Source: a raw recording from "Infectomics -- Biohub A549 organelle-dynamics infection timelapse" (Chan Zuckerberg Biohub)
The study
Live A549 human lung adenocarcinoma cells carrying fluorescent reporters are imaged over time on Mantis, a combined label-free and light-sheet microscope, with or without flavivirus. For this marker the archive has 16 fields with Zika virus (MOI 5, well B4) and 4 uninfected fields (well A4).

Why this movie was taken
It is one Zika field from a systematic collection on organelle dynamics during infection, not chosen for what it shows. Left, fluorescence: green is G3BP1, a cytosolic protein that gathers in stress granules; magenta is pAL17, a viral infection reporter. From general knowledge, not the record, such sensors are anchored in the endoplasmic reticulum and move into the nucleus once cut by the viral protease. Right, label-free phase of the same field, one plane. 67 frames, 30 min apart, 3 to 36 h after infection (taking the archive's time as the first frame); 0.227 µm per pixel. Fluorescence is a projection that may not span the whole cell depth, shown at gamma 0.7 with fixed contrast; the brightest parts can saturate. Bleaching, drift and focus are uncorrected. Fields of one well may overlap.

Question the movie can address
Do the distributions of G3BP1 and the infection reporter, and the appearance of the cells, change over time after Zika virus is added, and if so when and in which cells?

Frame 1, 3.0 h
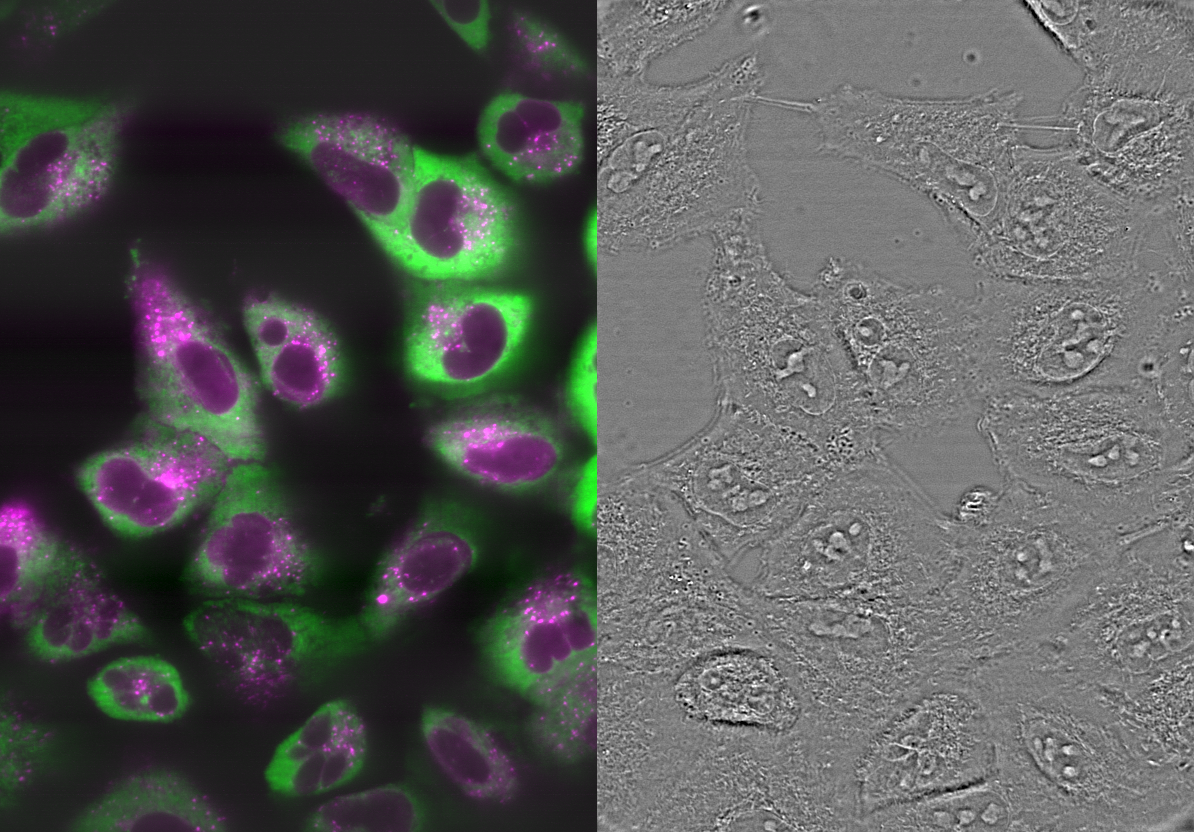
These A549 lung epithelial cells are the host, and Zika virus needs their endoplasmic reticulum to translate its polyprotein and build replication compartments. The viral protease cuts that polyprotein, and pAL17 probably reports this activity by leaving the ER membrane for the nucleus once cleaved. G3BP1 follows the host's side: when stress kinases such as PKR stall translation, released mRNAs and G3BP1 condense into stress granules, although in other studies Zika often blunts this response. The movie can test whether, and in which cells, protease activity, granules and damage appear.

At 3 h, the cells look unstressed. G3BP1 is diffuse through the cytosol and excluded from nuclei, with no evident granules, and its level differs widely between cells, probably from uneven expression. pAL17 forms puncta beside the nucleus, often in the hollow of a kidney-shaped one, where the Golgi and lysosomes usually cluster; these may be reporter in transit or degradation, or autofluorescence. Nuclei already carry a dim signal, a baseline against which any later import must be judged. Most cells are flat and spread, with prominent nucleoli, around open gaps. Lobed nuclei, and one cell with a small extra nucleus, probably reflect this cancer line's unstable genome rather than infection.

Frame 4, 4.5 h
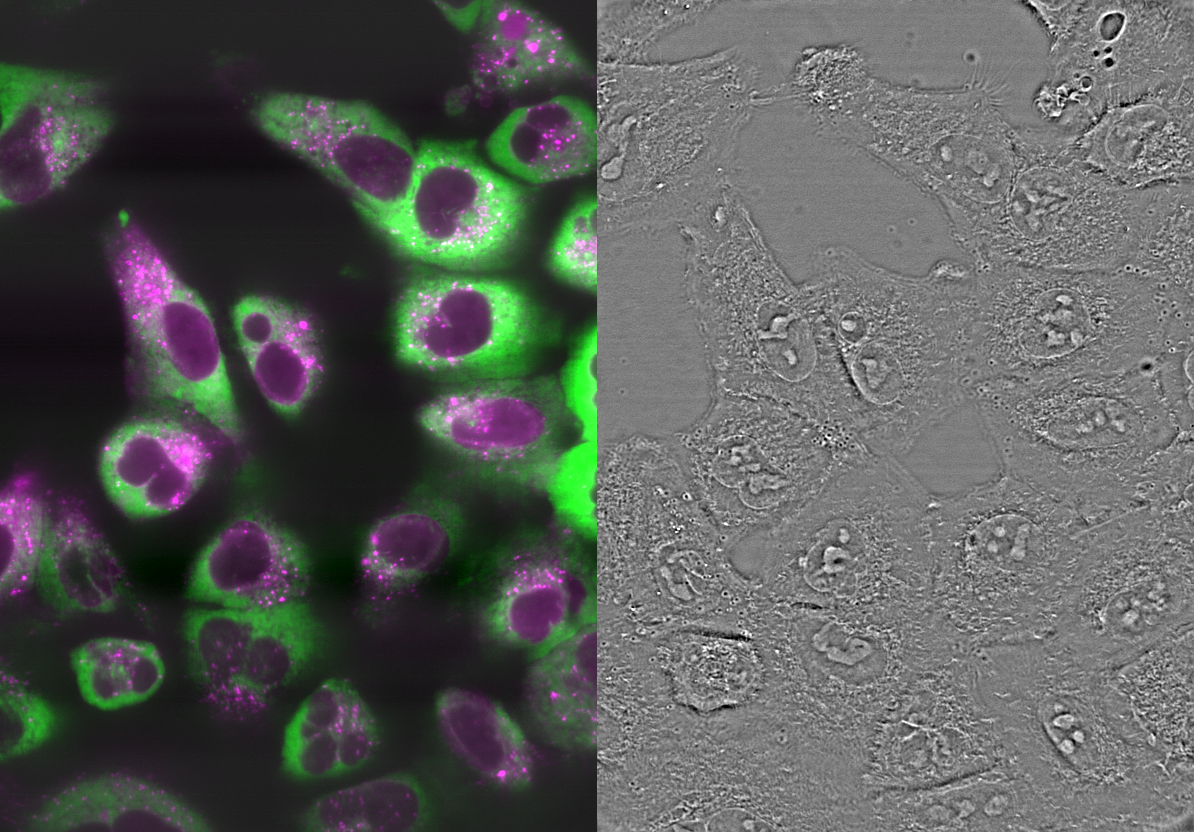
Infection has not yet produced a readable response: over these 90 minutes pAL17 does not clearly rise in any nucleus, and G3BP1 stays diffuse without distinct stress granules. Viral protease may still be too scarce to release much reporter, or some of these cells may not be infected. The pAL17 puncta regroup around the nuclei, and a few larger ones move within their cells, as expected of mobile endosomes or lysosomes. Whitish puncta in cells rich in G3BP1 probably reflect overlap with its bright cytosolic background rather than granules.

The cells remain motile, extending and retracting edges along the gaps, and notched nuclei change shape as their cells move. One cell at the upper edge behaves differently: by 4.0 h it contains large vacuoles, and by 4.5 h some large round bodies carry strong pAL17 signal. Swollen endolysosomes or engulfed debris would fit; with one cell this early, Zika cannot be held responsible.

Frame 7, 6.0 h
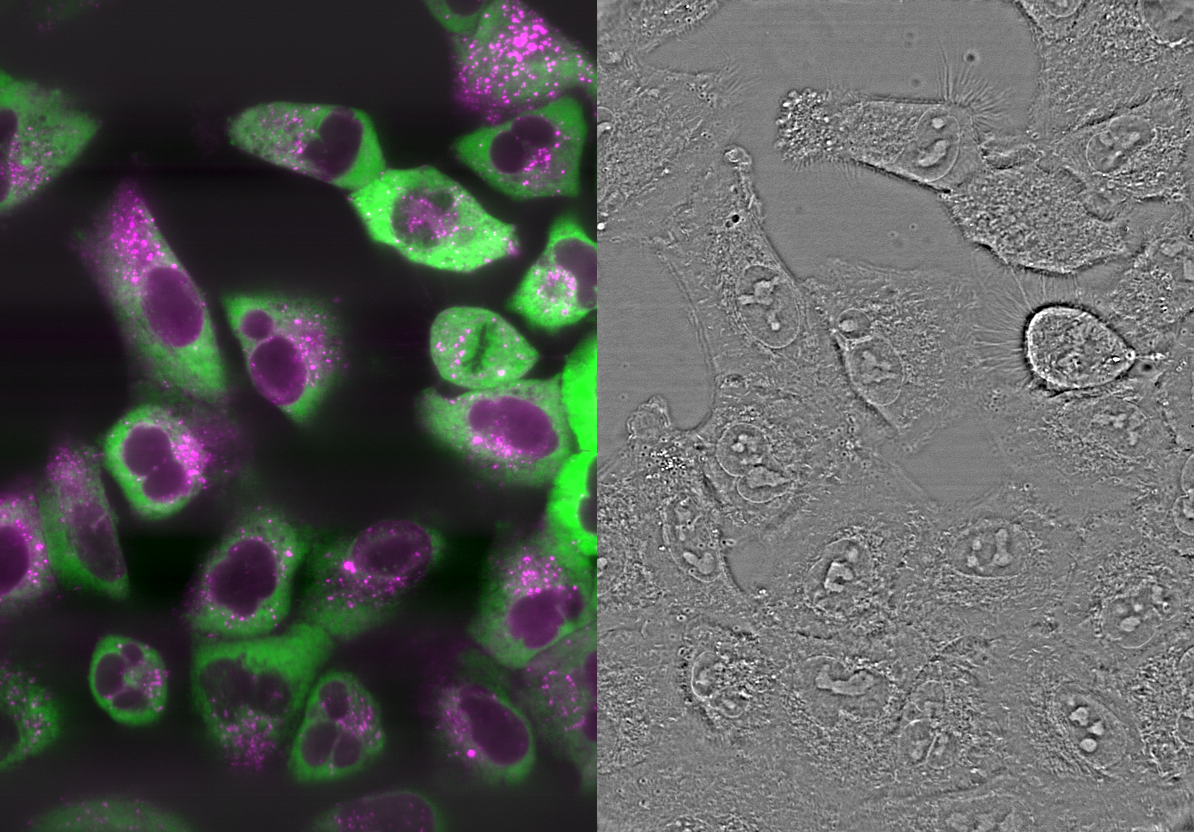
One host cell has entered mitosis, so at least this cell can still run its division programme 6 h after virus was added. Its nucleus was intact at 5.5 h. By 6.0 h it has rounded up, trailing retraction fibres, and a narrow bar that excludes G3BP1 crosses its middle: chromosomes aligned on a metaphase plate seen edge-on. The nuclear envelope has therefore broken down within 30 minutes, letting nuclear pAL17 mix with the cytosol, while its puncta scatter as discrete bodies. This loss of nuclear signal reflects division, not infection.

The neighbour above contracts into an angular shape, with pAL17 puncta now lying over its nucleus rather than clearly inside it. The adjoining motile cell has swung its front upward and back again, leaving retraction fibres behind. The upper-edge cell now holds many more bright pAL17 puncta, its large vacuoles less evident, probably an active endolysosomal system. Elsewhere, neither sustained nuclear pAL17 import nor clear stress granules appear.

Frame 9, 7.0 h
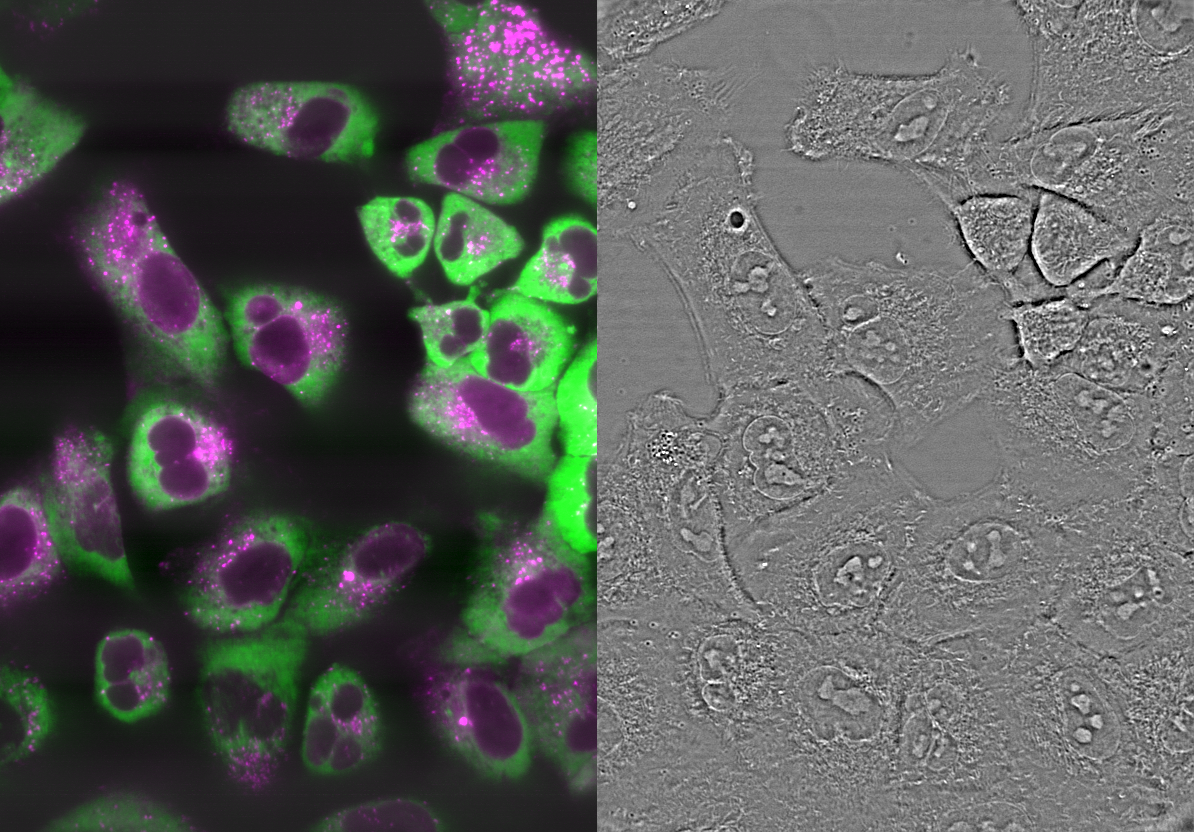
Two host cells complete chromosome segregation within an hour, so 7 h after virus was added these cells can still carry division through. The metaphase cell had separated into two compact daughters by 6.5 h, with small G3BP1-filled blebs near the cleavage zone, as expected when the cortex contracts strongly. By 7.0 h both daughters have G3BP1-excluding nuclei again and are flattening, the right-hand one faster.

The angular neighbour follows: it is round with a central plate at 6.5 h and a pair of daughters by 7.0 h. Its contraction and the puncta over its nucleus at 6.0 h, noted earlier, were therefore probably mitotic entry. In the daughters, pAL17 puncta regroup beside or between lobes of the new nuclei, probably as endomembranes recluster around the centrosome. The nuclei regain only dim pAL17, which indicates re-formed envelopes rather than protease activity.

A vacuole excluding both reporters swells in the elongated cell, possibly a macropinosome. Stress granules and sustained pAL17 import remain absent.

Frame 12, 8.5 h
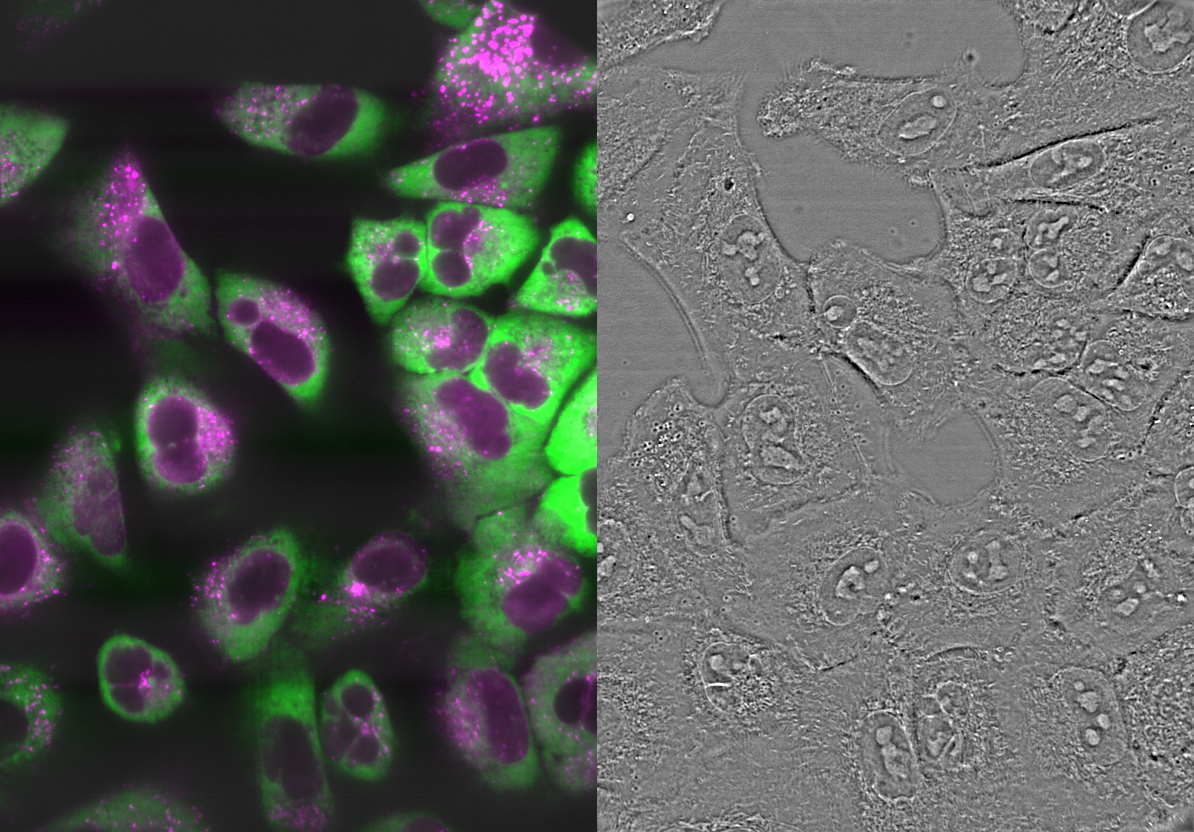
The four daughter cells complete mitotic exit, spreading back into the epithelial sheet, so 8.5 h after virus was added the host can still rebuild interphase architecture. The compact daughters re-adhere and flatten: the slower lower-left one catches up with its sister, gaps between them narrow, and their dark phase margins largely fade by 8.5 h. Their nuclei enlarge and nucleoli become distinct, consistent with resumed ribosomal transcription. As the daughters spread, G3BP1 looks less intense, probably because they are thinner rather than losing protein.

Several new nuclei are bilobed or notched, with pAL17 puncta in the hollow. Irregular nuclear reassembly, perhaps around the centrosome and its membranes, can therefore produce this shape without infection damage.

In the elongated cell, the vacuole gives way to smaller ones and shrinks, favouring a transient macropinosome. The upper-edge cell's pAL17 bodies gather into larger clumps, suggesting endolysosomal clustering or fusion. Sustained nuclear pAL17 import and stress granules remain absent.

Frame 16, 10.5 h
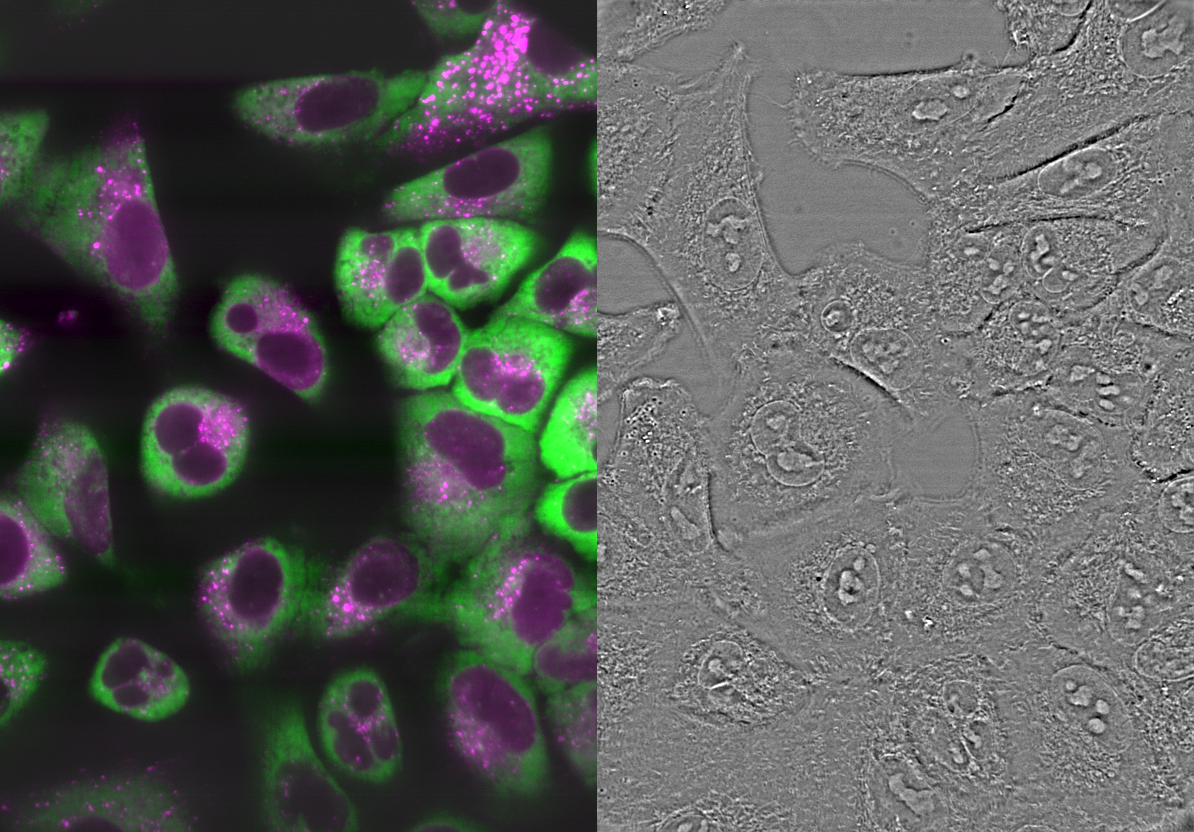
The host epithelium stays motile and proliferative 10.5 h after virus was added. A cell at the lower right rounds up by 9.0 h and appears as an adjoining pair by 9.5 h that flattens by 10.5 h: probably another division, although the field edge hides part of it. Cells also spread into open space. The central gap narrows, and a thin front enters the left-hand gap by 10.5 h with a cluster of pAL17 puncta near its tip.

The uppermost elongated cell withdraws its blunt left end, briefly a rounded bulb at 9.0 h, and spreads toward the upper-edge cell. The latter extends toward it, and its pAL17 bodies disperse into the extension, so their earlier clumping was reversible traffic rather than progressive fusion.

Several recent daughters keep or deepen nuclear lobes around clustered puncta, consistent with centrosomal membranes and microtubules shaping the nucleus. Neither sustained nuclear pAL17 import nor stress granules are evident, so protease activity remains undetected here.

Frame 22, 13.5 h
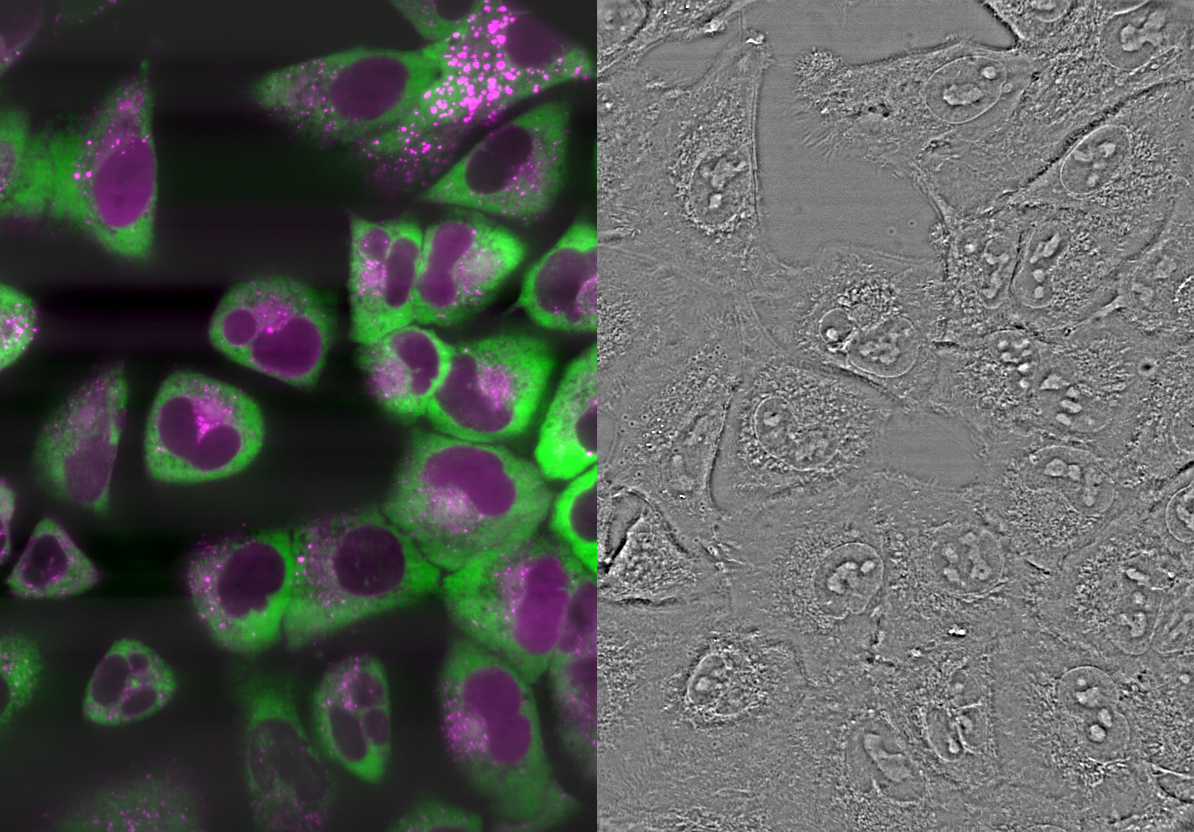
The host cells still divide and migrate at 13.5 h, but some may be starting to reorganise perinuclear membranes and to import a little pAL17. In the large cell below the recent daughters, pAL17 shifts from separate puncta toward a smoother patch in a deepening nuclear hollow; the small daughter's nucleus likewise bends into a crescent around a hazy patch. In other work flaviviruses concentrate host ER into a perinuclear replication compartment [PMC10754076]. That is possible here, but centrosomal Golgi and endolysosomes would look similar, and lobed nuclei predate this change.

At the left edge, a cell rounds up by 13.0 h and is replaced by small adjoining cells by 13.5 h, so another division is likely. Spreading cells close the left-hand gap, and two lower cells form a broader contact as a pAL17 cluster disperses. The upper-edge cell's pAL17 bodies spread farther apart.

Nuclear pAL17 has risen by about a quarter since 10.5 h in that large cell and by about half in a spread cell at the lower right, while the already brighter upper-left nucleus hardly changes. The few nuclei followed over the same hours in uninfected fields stayed level or dimmed, so the earliest protease release may begin here. G3BP1 remains diffuse.

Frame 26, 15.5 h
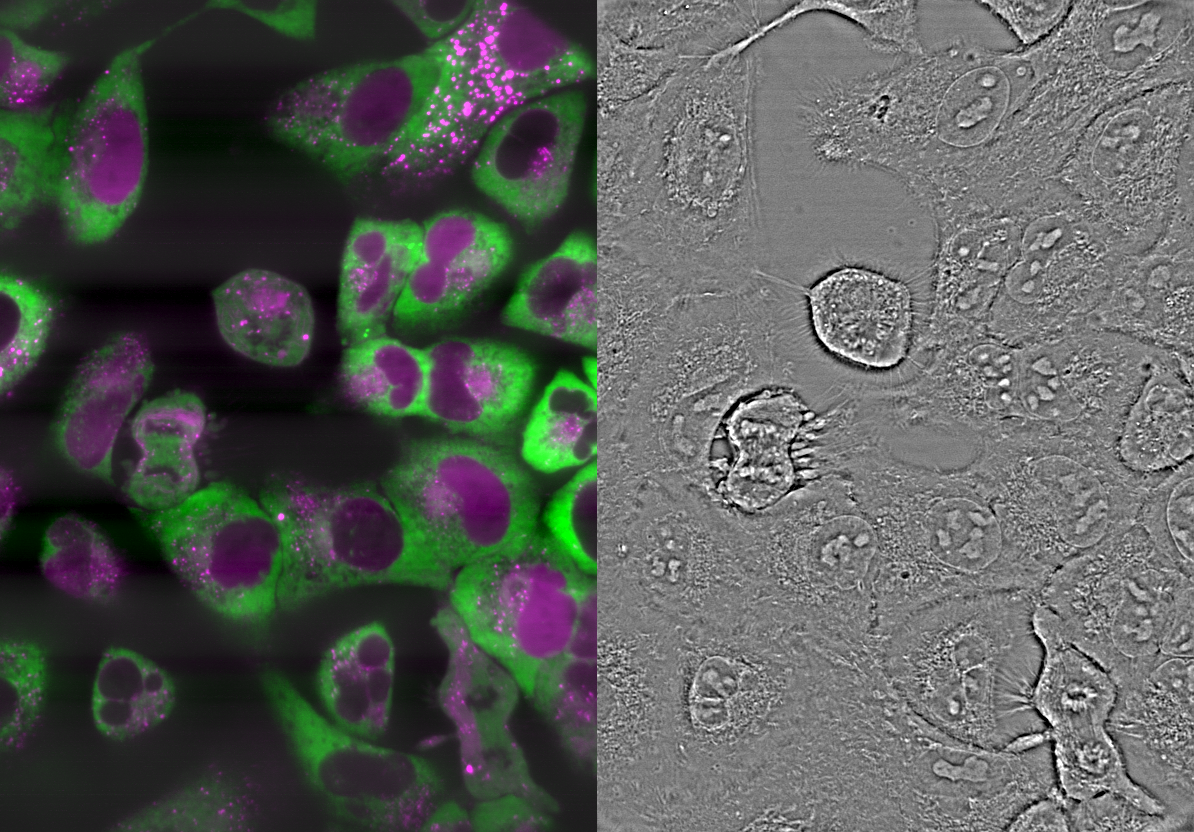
Some host cells now import pAL17 convincingly while others go through a cluster of divisions, so probable viral protease activity and the cell cycle coexist at 15.5 h. Nuclear pAL17 in the lower-right spread cell has about doubled since 10.5 h, and it is also up in the large cell suspected earlier and in the right-hand upper daughter, while an adjoining cell's nucleus stays dim. Such cell-to-cell difference argues against a general brightening and fits uneven infection.

The left-central cell with strong pAL17 in its nuclear hollow is round by 15.0 h. By 15.5 h it has two G3BP1-excluding chromosome masses with a furrow between them. Its pAL17 cluster stays together as a cap and mostly lies in the upper half, so the daughters may inherit these membranes unequally. Its bilobed neighbour rounds and loses its nuclear outline at 15.5 h, probably early mitosis. A lower-right cell stretches into a waisted shape with two dark centres, probably dividing without rounding fully. At the right edge, a cell blebs at 14.5 h and then shows a small lobed nucleus.

In the large suspected cell the perinuclear pAL17 patch persists but the hollow does not deepen, so a replication factory remains open. A few G3BP1 specks appear at the upper daughters' borders at 15.5 h, too sparse and peripheral to call stress granules.

